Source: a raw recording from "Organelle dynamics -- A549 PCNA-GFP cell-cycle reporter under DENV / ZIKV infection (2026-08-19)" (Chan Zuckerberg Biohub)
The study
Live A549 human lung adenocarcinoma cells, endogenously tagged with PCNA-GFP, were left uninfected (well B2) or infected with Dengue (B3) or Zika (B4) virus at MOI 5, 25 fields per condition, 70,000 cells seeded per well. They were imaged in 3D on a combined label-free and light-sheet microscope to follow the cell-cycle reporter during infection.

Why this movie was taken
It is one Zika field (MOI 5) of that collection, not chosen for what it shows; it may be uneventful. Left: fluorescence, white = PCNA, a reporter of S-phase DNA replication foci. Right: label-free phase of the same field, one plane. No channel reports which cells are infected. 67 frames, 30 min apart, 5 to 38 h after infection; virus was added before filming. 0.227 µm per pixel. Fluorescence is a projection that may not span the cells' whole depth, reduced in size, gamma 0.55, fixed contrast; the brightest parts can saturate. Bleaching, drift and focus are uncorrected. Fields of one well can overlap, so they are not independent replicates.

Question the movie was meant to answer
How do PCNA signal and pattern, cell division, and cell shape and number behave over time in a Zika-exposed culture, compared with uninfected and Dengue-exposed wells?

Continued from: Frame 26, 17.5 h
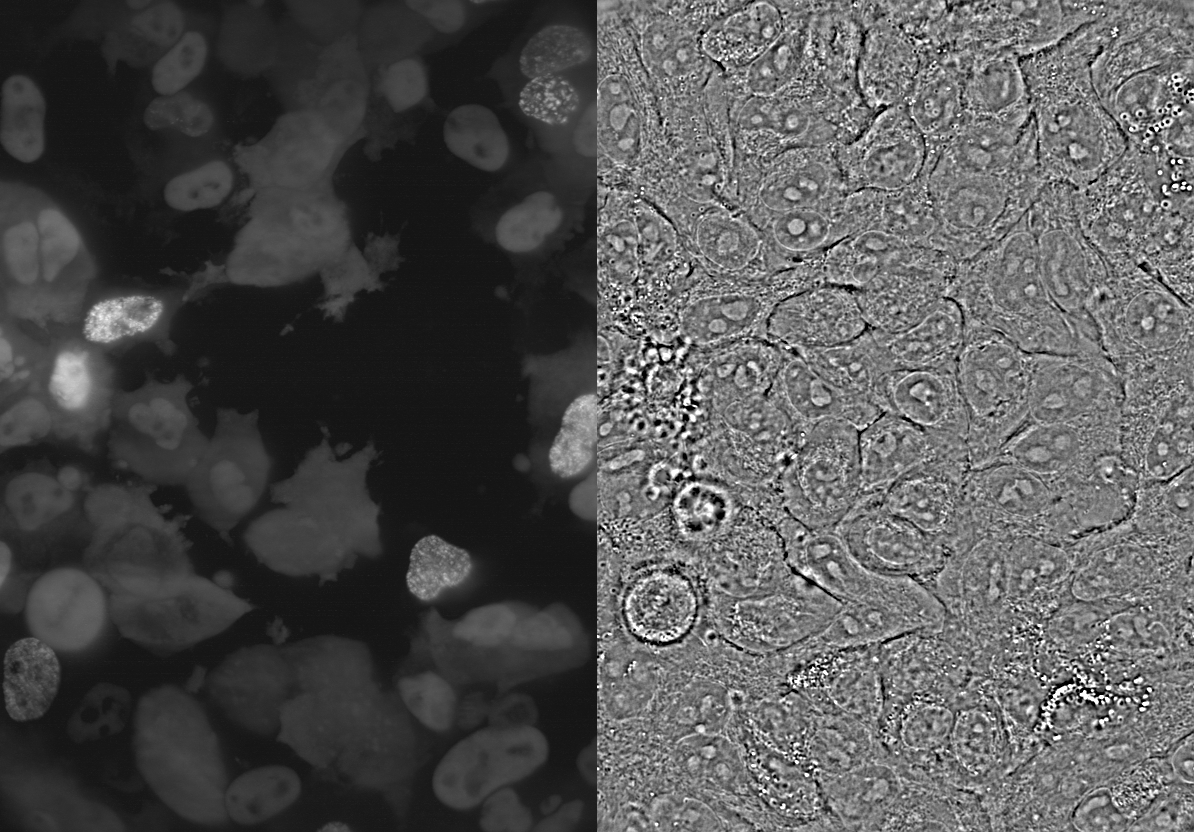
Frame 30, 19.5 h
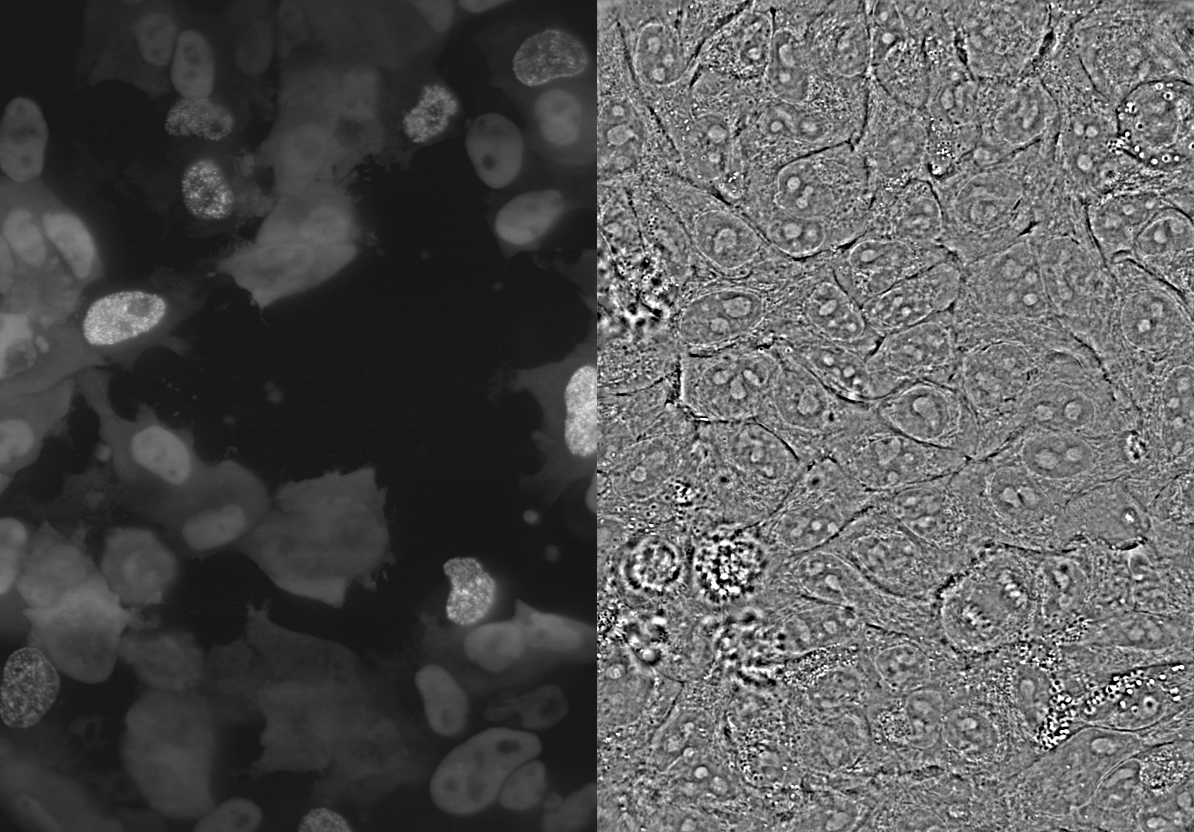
Death, division and new replication run side by side. The compact bright body left by the S-phase cell breaks by 18.0 h into granular fragments that largely disappear by 19.0 h, which supports apoptosis, though its cause stays unknown.

The rounded cell traced to the two-lobed nucleus shows a faint PCNA-poor bar at 17.5 h, probably its metaphase plate. By 18.0 h it is two blebbing bodies, each with its own dark bar of chromatin, so it divided despite the deformity. Its neighbours fare worse: a PCNA-positive cell beside it blebs by 18.0 h, and the two flattened daughters of the 13.5 h division retract by 18.5 h and are round, granular and dimmer by 19.5 h, probably detaching or dying. Crowding in this patch blurs identities, and infection cannot be assigned.

At 19.5 h, phase resolves two parallel chromosome plates in a rounded cell near the lower centre, which is anaphase. It lacks visible PCNA, so weakly labelled cells divide too, and PCNA alone undercounts cycling.

Three upper nuclei gain foci at about 18.0, 18.5 and 19.5 h, probably entering S, while one at the upper right loses its coarse foci by 18.5 h. The central daughters' nuclei become smoother and brighter as PCNA re-imports.

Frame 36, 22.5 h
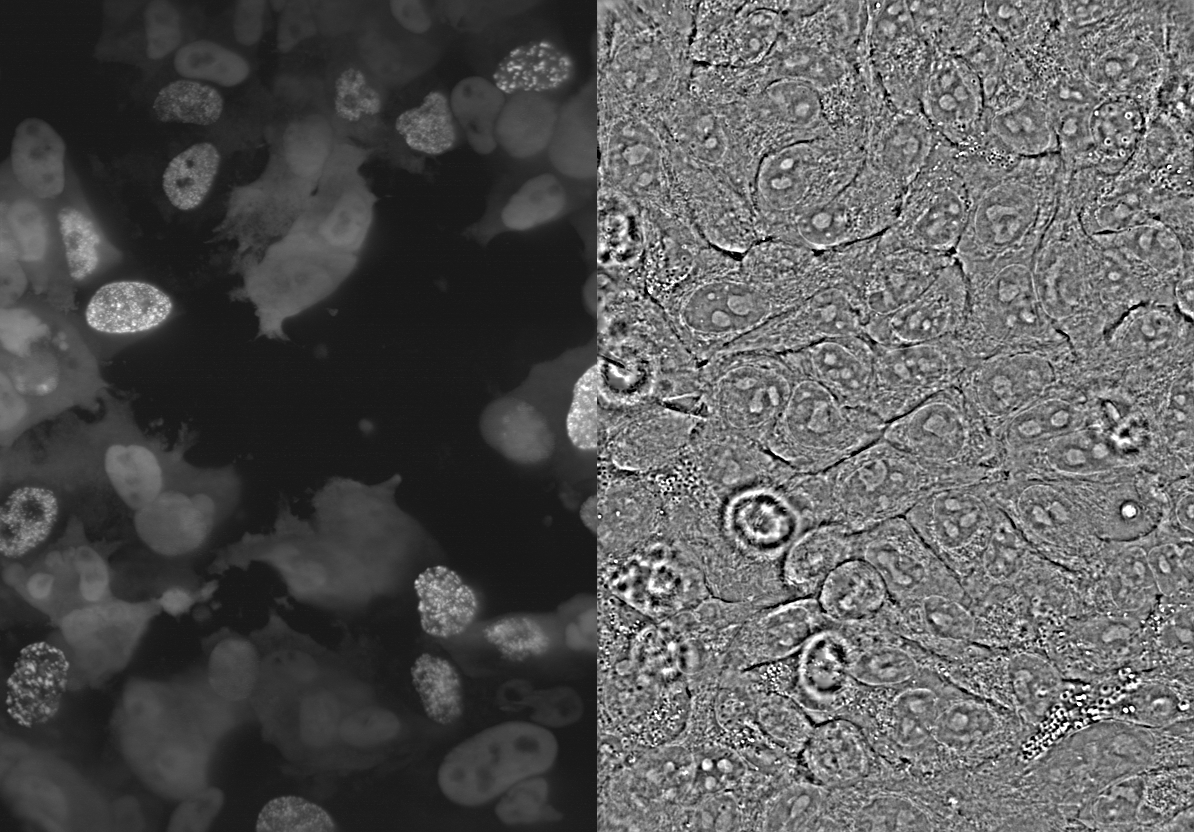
The culture shifts from division toward a new round of replication. At least five more nuclei switch from smooth PCNA to foci: one on the left by 20.5 h, one at the lower left by 21.0 h, one near the top and one at the lower right by 21.5 h, and the latter's neighbour by 22.0 h. S-phase entry is the likeliest reading, and it argues against a general block before replication.

Division has not stopped. The upper-right cell that lost its foci by 18.5 h fills with PCNA as it rounds by 20.0 h and gives paired bodies by 20.5 h, so its G2 lasted about 1.5 h. Phase shows it ringed with refractile vesicles, so that vesiculation did not prevent division.

Older S-phase nuclei progress slowly. The left-hand nucleus that entered by 16.5 h still holds dense foci 6 h later, while others at the upper right and lower left coarsen. The upper central daughter nucleus stays smooth, probably in G1.

On the left, a cell where the two-lobed nucleus divided shows several small PCNA-positive compartments by 21.5 h. If it is a daughter, missegregated chromosomes probably formed micronuclei, though overlap remains possible. Granular rounded bodies persist there, and more cells round up near the lower centre around 21.5 h; infection cannot be assigned.

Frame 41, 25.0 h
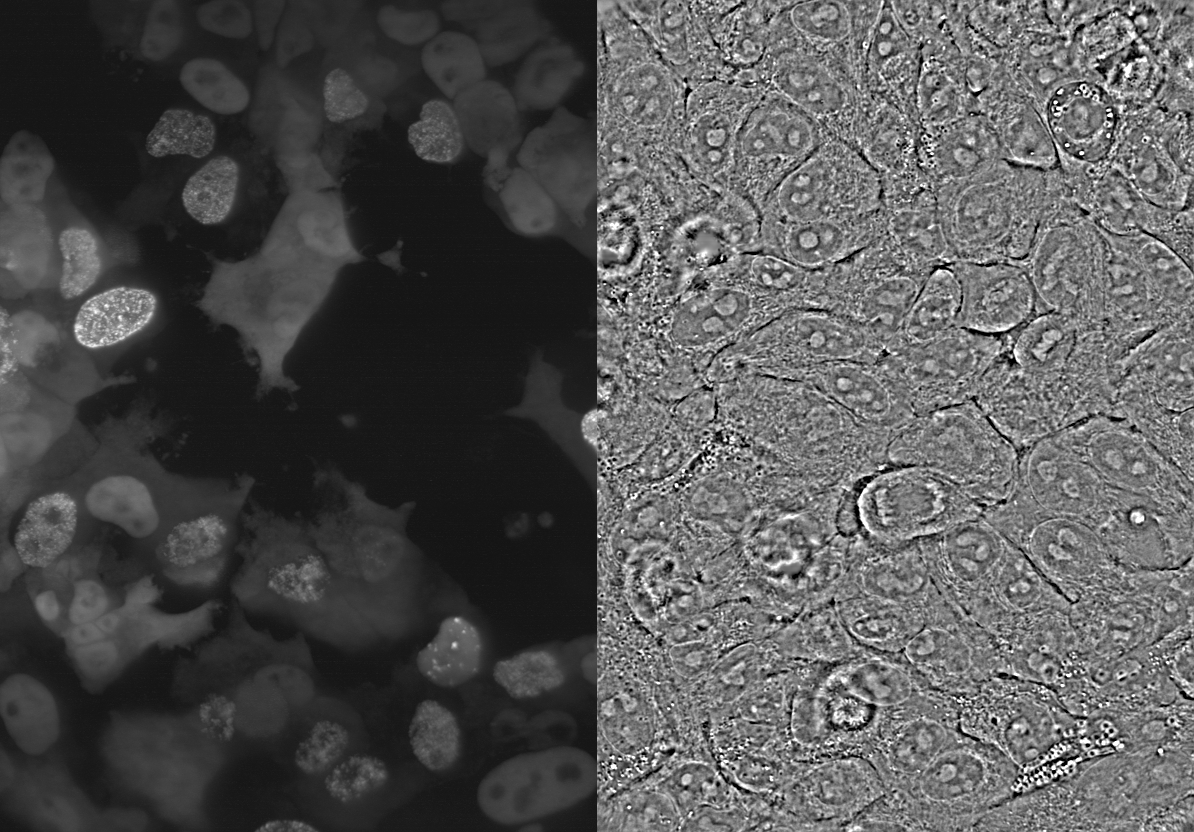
Many daughters of the earlier division wave now start replicating. Foci appear in one bottom nucleus at 24.0 h, then by 24.5 h in at least four more near the centre and bottom, each within one 30-min step. If these descend from the 16.5 h divisions, which dense overlap leaves unproven, their G1 lasted about 8 h, with no sign of a general G1 block.

Older cells finish S phase: foci collapse in the upper-right nucleus by 23.0 h, the lower-left by 23.5 h and the lower-right by 25.0 h. The upper-right cell probably rounds by 24.5 h and becomes blebbing bodies by 25.0 h, suggesting a short G2. Near the centre, a cell without clear PCNA shows paired chromosome plates, which is anaphase.

The two lower-central cells rounded by 22.5 h stay granular and unresolved, too long for ordinary mitosis; arrest, detachment or death is likelier. At the upper right, refractile vesicles ring one nucleus. Stress or infection could produce this, but neither is identified.

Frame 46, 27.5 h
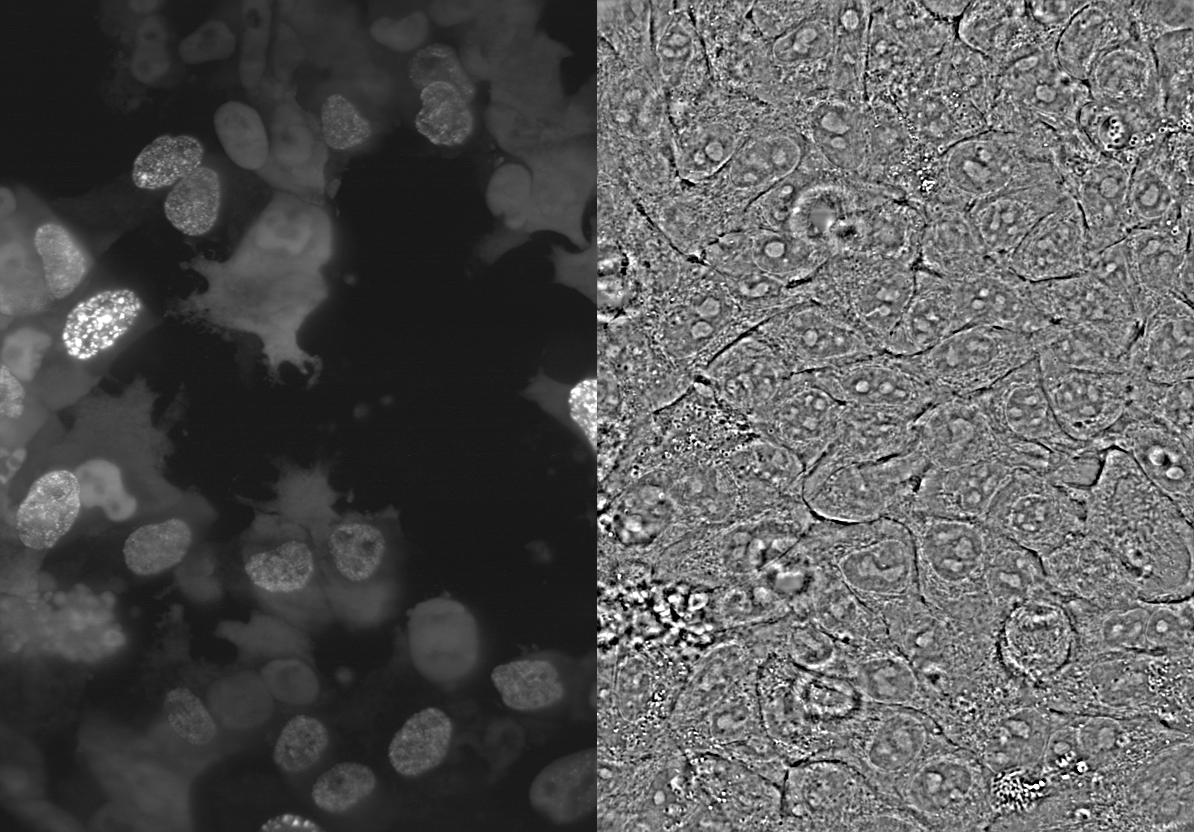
Death becomes more visible while replication and division continue. At the lower left, a rounded, granular cell breaks into refractile bodies by 26.0 h; by 27.5 h PCNA there fills clustered blebs where a neighbouring cell with several small nucleus-like compartments had been spread. Apoptotic fragmentation of one or two overlapping cells is likely. Failed mitosis is a possible trigger, as is infection, but neither is shown.

The lower-right nucleus that finished replicating around 25.0 h stays smooth until PCNA floods its cell at 27.0 h. By 27.5 h the cell is round, with a plate-like band in phase that suggests metaphase, so G2 lasted roughly 1.5 to 2 h. Cells without clear PCNA also show mitotic plates at 25.5 and 26.0 h.

A nucleus right of the lower centre gains foci by 25.5 h, about an hour after its neighbour, probably entering S. The brightest left-hand nucleus gathers PCNA into fewer, larger foci, approaching late S. If it is the one that entered by 16.5 h, its S phase has lasted 11 h.

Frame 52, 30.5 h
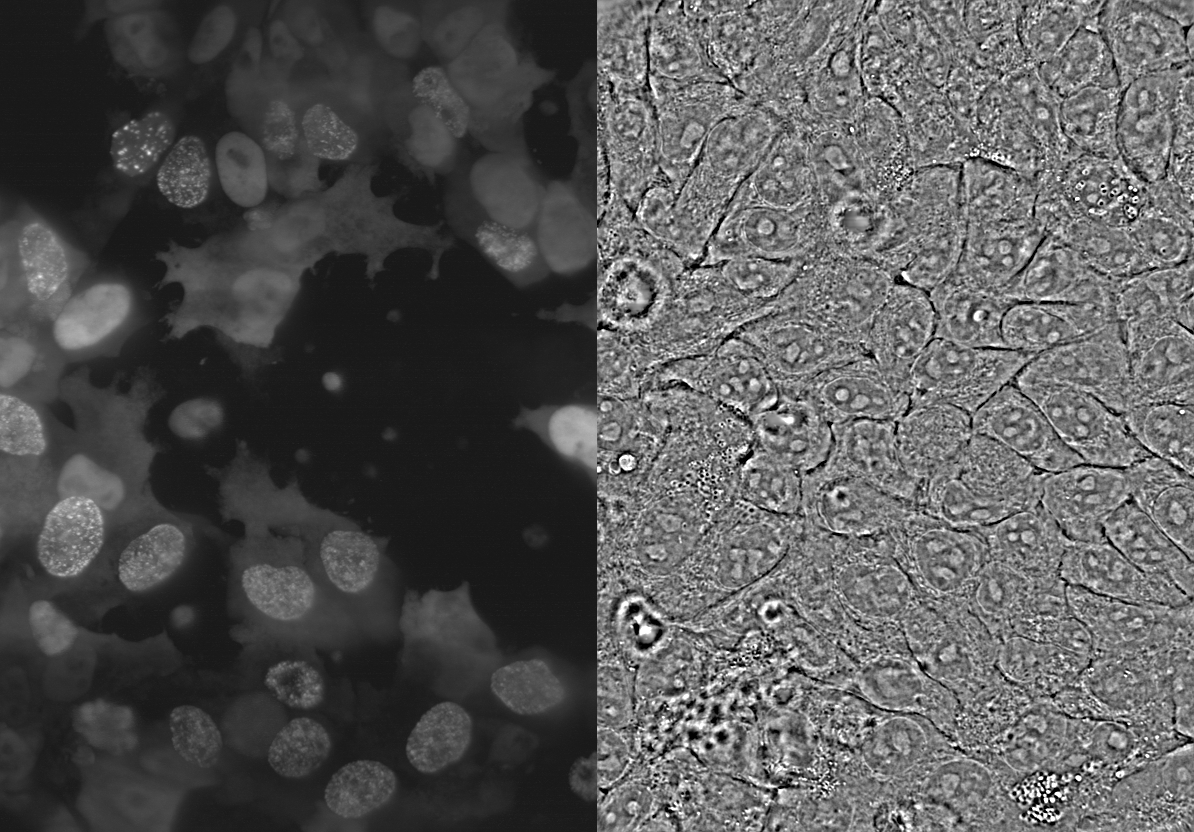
Two bright nuclei finish S phase but do not yet divide. The left-hand nucleus goes from crowded, large PCNA foci at 28.0 h to sparse spots at 28.5 h and a smooth nucleus by 29.0 h, while the right-edge nucleus does the same by 29.5 h. Clamp unloading is therefore the fast end of a slow phase: the left nucleus entered by 16.5 h, so its S phase took about 12.5 h. The right-edge one, partly outside the field, gained foci at 14.0 h, about 15 h earlier. The left nucleus is still smooth and intact at 30.5 h, so its G2 has lasted at least 1.5 h.

The lower-right mitotic cell divides: a cleft splits it into two bodies at 28.0 h, and they respread. By 29.5 h phase shows a nucleus in the lower daughter, yet PCNA there is no stronger than in the cytoplasm, so its re-import is slow. A rounded, PCNA-dim cell at the right edge shows parallel plates at 28.0 h, probably anaphase.

New S-phase entry is likely in a nucleus near the top, which gains foci by 30.0 h, and in a bottom nucleus with clumped foci by 30.5 h; an upper-left nucleus coarsens toward late S.

The lower-left PCNA-filled blebs fade as refractile debris disperses, supporting apoptotic breakdown. A PCNA-positive body near the centre-left by 30.5 h could be a drifting cell or fragment.

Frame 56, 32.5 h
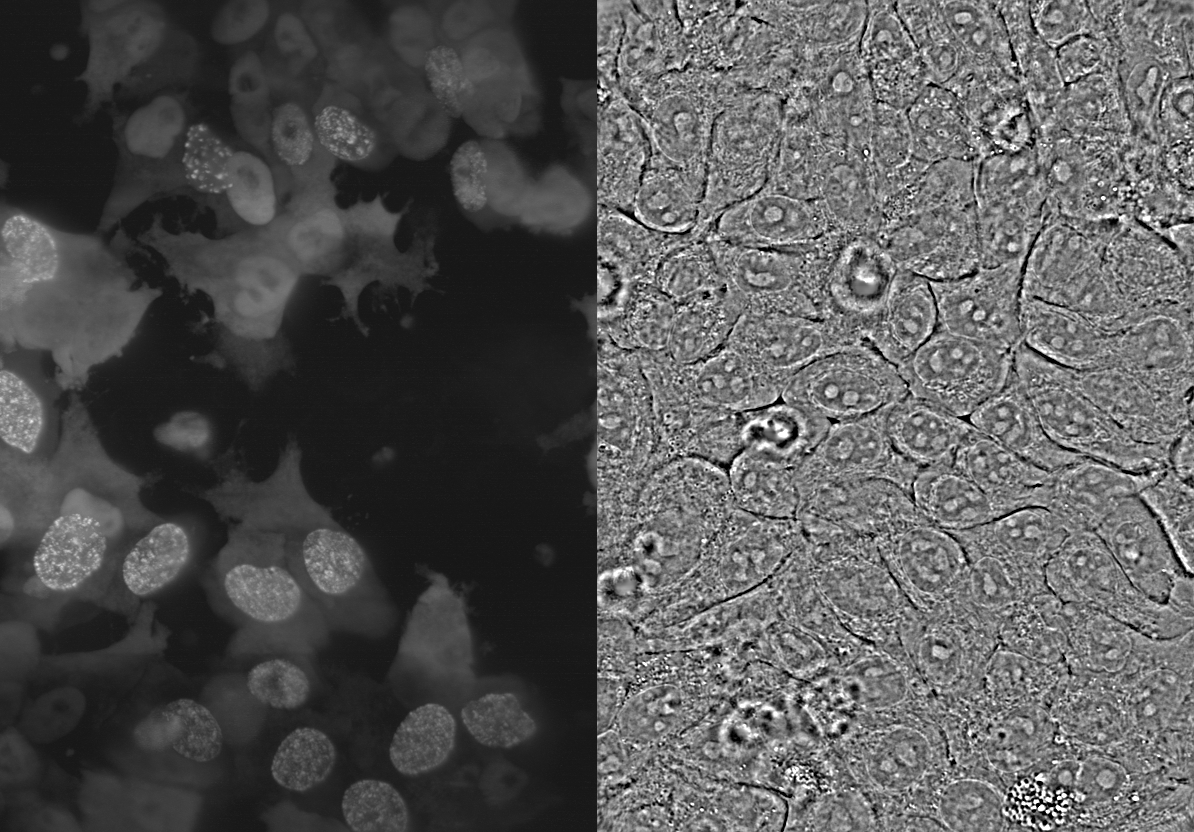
The left-hand nucleus that finished replicating by 29.0 h now divides. It is intact at 30.5 h, then PCNA floods its rounded cell at 31.0 h, and the cell flattens from 31.5 h. G2 therefore lasted about 2 h. In PCNA this looks like one broad body, but by 32.0 to 32.5 h phase shows two adjacent new nuclei with a border forming between them, so a daughter pair is likely. PCNA remains spread evenly through both, as in the lower-right daughters: envelopes have re-formed but import lags. The right-edge nucleus stays smooth until 31.5 h, then largely leaves the field with its fate unresolved.

In the coarsening upper-left nucleus, the foci collapse by 31.0 h. It remains smooth 1.5 h later, while its neighbour gathers fewer, larger foci, entering late S. The two left-hand nuclei also coarsen. The bottom nucleus with abrupt clumped foci keeps them for 2 h, supporting S phase.

The centre-left PCNA-positive body stays roughly in place, shrunken and refractile, favouring a dying cell or lodged remnant over a freely drifting cell. Vesiculated bodies persist at the lower left. The surrounding sheet remains largely intact, with no general cytopathic collapse.

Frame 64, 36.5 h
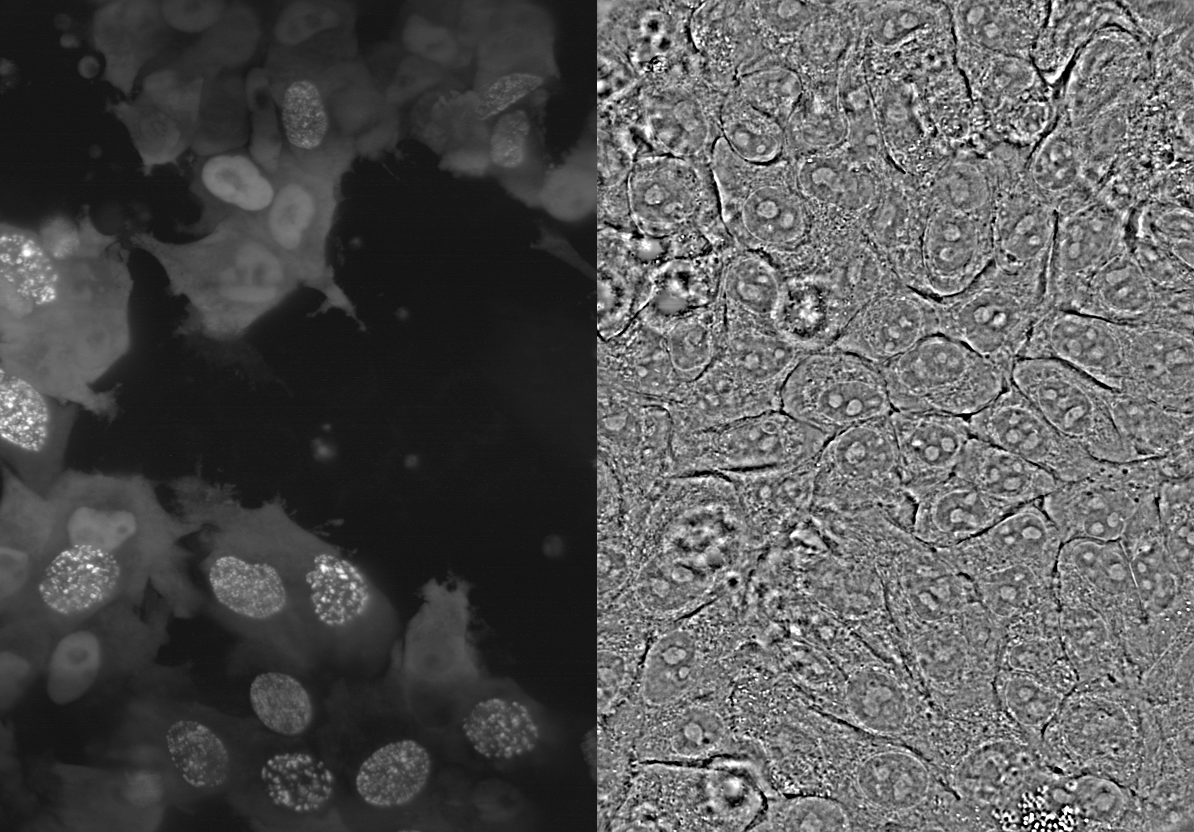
Late S phase, division and death overlap. PCNA gathers into fewer, larger foci in two left-edge nuclei, the right member of the lower-central pair, and two bottom nuclei. The lower-central one gained foci at 25.5 h and the left of the bottom two at 24.0 h, so they have replicated for 11 to 12.5 h; the lower-right one began at 22.0 h and is still replicating after 14.5 h.

Near the upper left, the nucleus smooth since 31.0 h gives way to PCNA filling its cell by 33.0 h, and phase shows paired blebbing bodies at 33.5 h, a division after a G2 of about 2 h. Its late-S neighbour loses its foci by 33.0 h and probably enters mitosis by 35.0 h, when a rounded cell with diffuse PCNA lies there. Farther along the top, a coarse-focus nucleus has sparse spots at 35.0 h, is smooth at 35.5 h, and loses its boundary by 36.0 h, probably entering mitosis.

One lower-left replicating cell dies: its nucleus, focal at 35.0 h, is replaced by refractile granules and PCNA fragments at 35.5 h. The centre-left remnant fades by 36.0 h, supporting death. A bright round body of untraced origin appears at the upper left by 33.0 h and stays rounded for about 3 h, favouring detachment or death over mitosis. Vesiculated cells accumulate there, but the sheet holds.

